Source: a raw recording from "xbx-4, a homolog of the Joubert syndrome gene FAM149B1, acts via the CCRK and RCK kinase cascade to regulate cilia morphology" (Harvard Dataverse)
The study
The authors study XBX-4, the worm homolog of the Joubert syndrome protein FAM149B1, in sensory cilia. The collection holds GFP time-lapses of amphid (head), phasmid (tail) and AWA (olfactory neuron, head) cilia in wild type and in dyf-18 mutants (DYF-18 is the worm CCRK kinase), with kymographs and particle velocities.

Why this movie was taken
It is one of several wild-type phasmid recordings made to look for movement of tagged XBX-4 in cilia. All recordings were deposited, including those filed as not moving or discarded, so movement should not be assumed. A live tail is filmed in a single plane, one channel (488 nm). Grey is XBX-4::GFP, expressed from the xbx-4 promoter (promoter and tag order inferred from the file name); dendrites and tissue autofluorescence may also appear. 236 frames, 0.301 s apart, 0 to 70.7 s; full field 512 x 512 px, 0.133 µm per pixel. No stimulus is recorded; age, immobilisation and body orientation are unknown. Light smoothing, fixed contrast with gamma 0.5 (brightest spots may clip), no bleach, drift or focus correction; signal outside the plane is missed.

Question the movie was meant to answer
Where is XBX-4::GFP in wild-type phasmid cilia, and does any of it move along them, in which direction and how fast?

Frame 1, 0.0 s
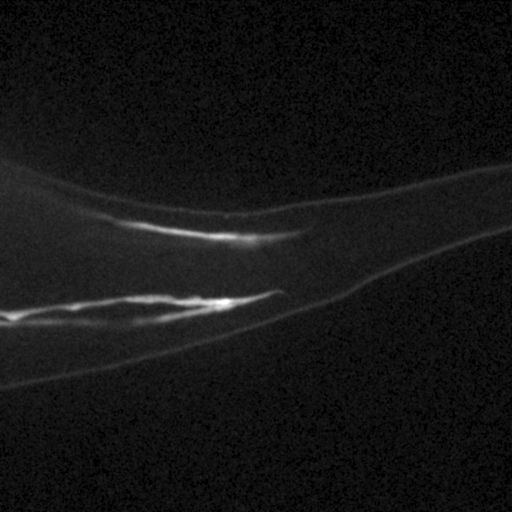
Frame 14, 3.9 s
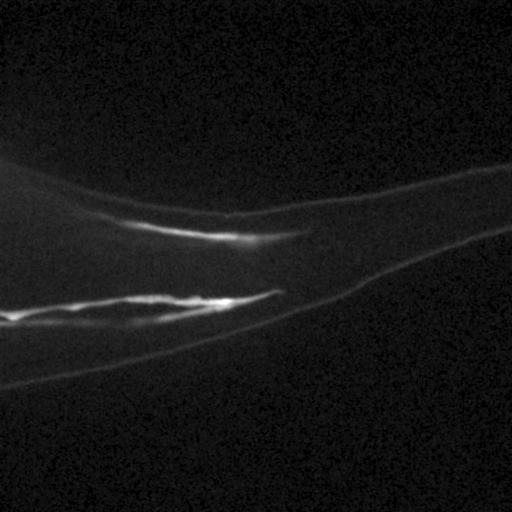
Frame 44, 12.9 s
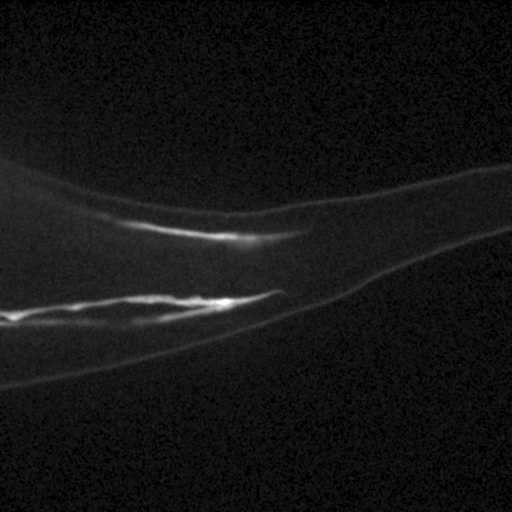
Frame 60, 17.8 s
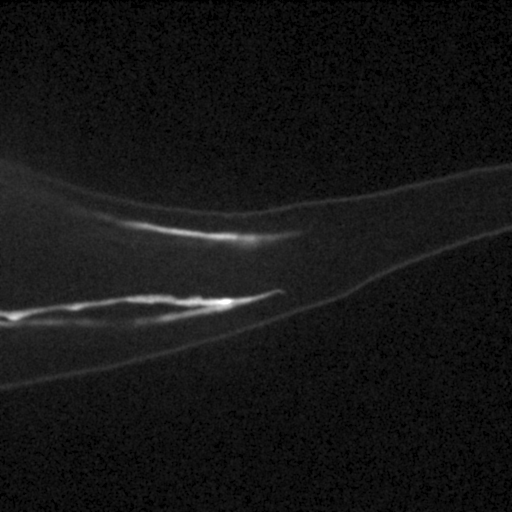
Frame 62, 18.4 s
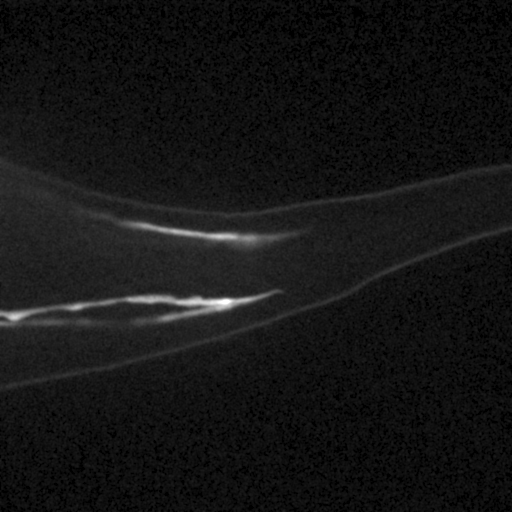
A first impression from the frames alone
Moving XBX-4 is a small modulation on a large steady ciliary pool. The notes measure pulses mostly 5 to 15% above a ciliary profile that stays constant for 70.7 s; the contact sheets show only the steady profile. Most ciliary XBX-4 is therefore outside resolvable trains. Inference: it could diffuse freely and meet trains only now and then, be bound along the axoneme or membrane, or ride many overlapping trains. These imply different roles: a soluble kinase regulator sampling the cilium, a structural component, or a train subunit.

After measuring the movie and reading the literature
Most ciliary XBX-4 is not in visible trains
In worm tail sensory cilia, only a minor share of the tagged Joubert-syndrome protein XBX-4 needs to be in moving packets (at most about a third under most assumptions tried), and the movies cannot tell whether the smooth remainder is anchored or freely drifting.

What this movie cannot answer comes first: without bleaching, an untagged control or a filmed train subunit, neither the state of the standing XBX-4 pool nor an absolute train fraction can be measured.

XBX-4, the worm counterpart of the Joubert-syndrome protein FAM149B1, works with the kinases that set cilium length. The first reader proposed that moving XBX-4 is a small ripple on a large steady pool. The ripple and the pool are both present in 2 of 2 organs here. The lower cilium is a narrow ridge 7.5-28 times brighter than its surroundings. Covariance along space and time finds anterograde motion near 0.65 um/s with an RMS of 2.2-2.3% of local signal against shuffled nulls of about 1.3%; dendrites of the same animal give 0.6-0.7%. Retrograde motion is nearly as strong in the lower organ and absent above null in the upper. Individual full-length tracks are few, so this is a statistical finding.

The 'constant profile' needs correcting. Signal falls 18% in the lower cilium and 39% in the upper, and near 30 s the lower dendrite brightens while the lower cilium and upper organ dim, which points to roll or focus shift. Only the normalised shape is steady.

Across other movies the standing profile is in 5 of 5. The ripple is in 2 of 3 wild types, one of them marginal, and 1 of 2 dyf-18 mutants. It is missing in wt_215 and dyf-18_176 even though injected 5% trains would have been detected there. These negatives count against regular transport but fit a mostly non-train pool.

How much rides trains? Assigning every fluctuation, noise included, to trains gives at most 8-33% in 5 of 5 wild-type organs; a wider grid gives up to 37% for this movie and 41% for one wt_204 setting. So most phasmid XBX-4 in wild type is probably outside discrete trains (about 80%), and the overlapping-train option is unlikely unless movers number in the hundreds per second or disperse strongly. In dyf-18_154 the bound reaches 48%, and some fits go higher, so I make no claim for the mutant. Diffusion, binding and overexpression remain open.

The deposit itself lists kymographs and velocities, so movement is the authors' result; the paper could not be opened. Tetrahymena LF4A, mostly immobile with rare IFT runs, is the nearest precedent; worm OCR-2 shows IFT lines obscured in ensemble kymographs and little FRAP recovery. What is new is only a bound on the train share for XBX-4: sound, ordinary, with the interesting half untested.

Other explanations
1. Many overlapping trains carry most of the signal. Test: simulated crowding. 30 evenly paced movers/s per cilium still matches only 24% of signal in the lower organ (34% in wt_204); full carriage would need hundreds per second (extrapolated as square root of rate). Strong speed dispersion, pausing or single-molecule movement off trains would weaken this. About 12%.
2. Mostly autofluorescence or light from outside the cilium. Narrow ridge far above tissue and cuticle argues against; the decisive untagged control does not exist here, and some blur from the base or second cilium is likely. Under 5% for most of the light.
3. Pool mainly freely diffusing. Needs bleaching; not runnable. About 40%.
4. Pool mainly bound to axoneme or membrane. Needs bleaching; not runnable. About 30-35%.
5. Streaks are body motion or focus. Dendrite control is about a third of ciliary amplitude; the main stack is not motion-aligned. About 8%.
6. Transgene overexpression enlarges the pool. Dendrites are also brightly filled; copy number unknown. Can coexist with 3 and 4 and is not excluded.

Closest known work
NEAREST, PMC6682161 (passages opened): Tetrahymena LF4A-GFP, an RCK kinase of the same pathway; most ciliary particles immobile, a few diffuse or move at IFT speed. Same: minor IFT-speed part on a larger non-train pool. Differs: the kinase rather than FAM149B1, another organism, TIRF that resolves immobility.
PMC9300729 (passages opened): C. elegans OCR-2::EGFP; IFT lines less clear than for train components and obscured; FRAP recovers only about 18-21% in 2 min; single molecules mainly diffuse with a small directed fraction. Same animal and kind of cilium; a membrane channel.
PMC4171540 (passages opened): GFP-ICK and GFP-MOK move by IFT; pool not quantified in the passages read.
PMC4519115 (search opening only): tubulin enters Chlamydomonas cilia by diffusion and as low-frequency IFT cargo.
PMC13126320 and PMC9391949, passages opened: xbx-4 behaviour and pathway, no XBX-4 imaging in what was read.
LEFT AS NEW: only a numerical bound on the train-borne share for this protein.

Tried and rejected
Full-length line filter: few events and low power in wild type. Focus or bleach decline to separate bound from diffusing: rejected, cilium and dendrite change in opposite directions at 29.5-31 s. Base intensity: rejected, clipped by display scaling. Late wt_222 frames: rejected, signal lost. Comparing train fraction between genotypes: rejected, one of two mutants moves and its train rate differs.
PROJECTION/PROCESSING: single plane, no z-projection. The 0.8 px smoothing, gamma 0.5 (inverted) and 7 px averaging lower contrast; a 3 px line gives the same amplitude (2.30 vs 2.26%), and the simulated spots of sigma 0.25-0.40 um allow for blur. Averaging could not create direction. Out-of-focus light and two superposed cilia could dilute contrast; the second is in the simulation, the first only through local background subtraction.

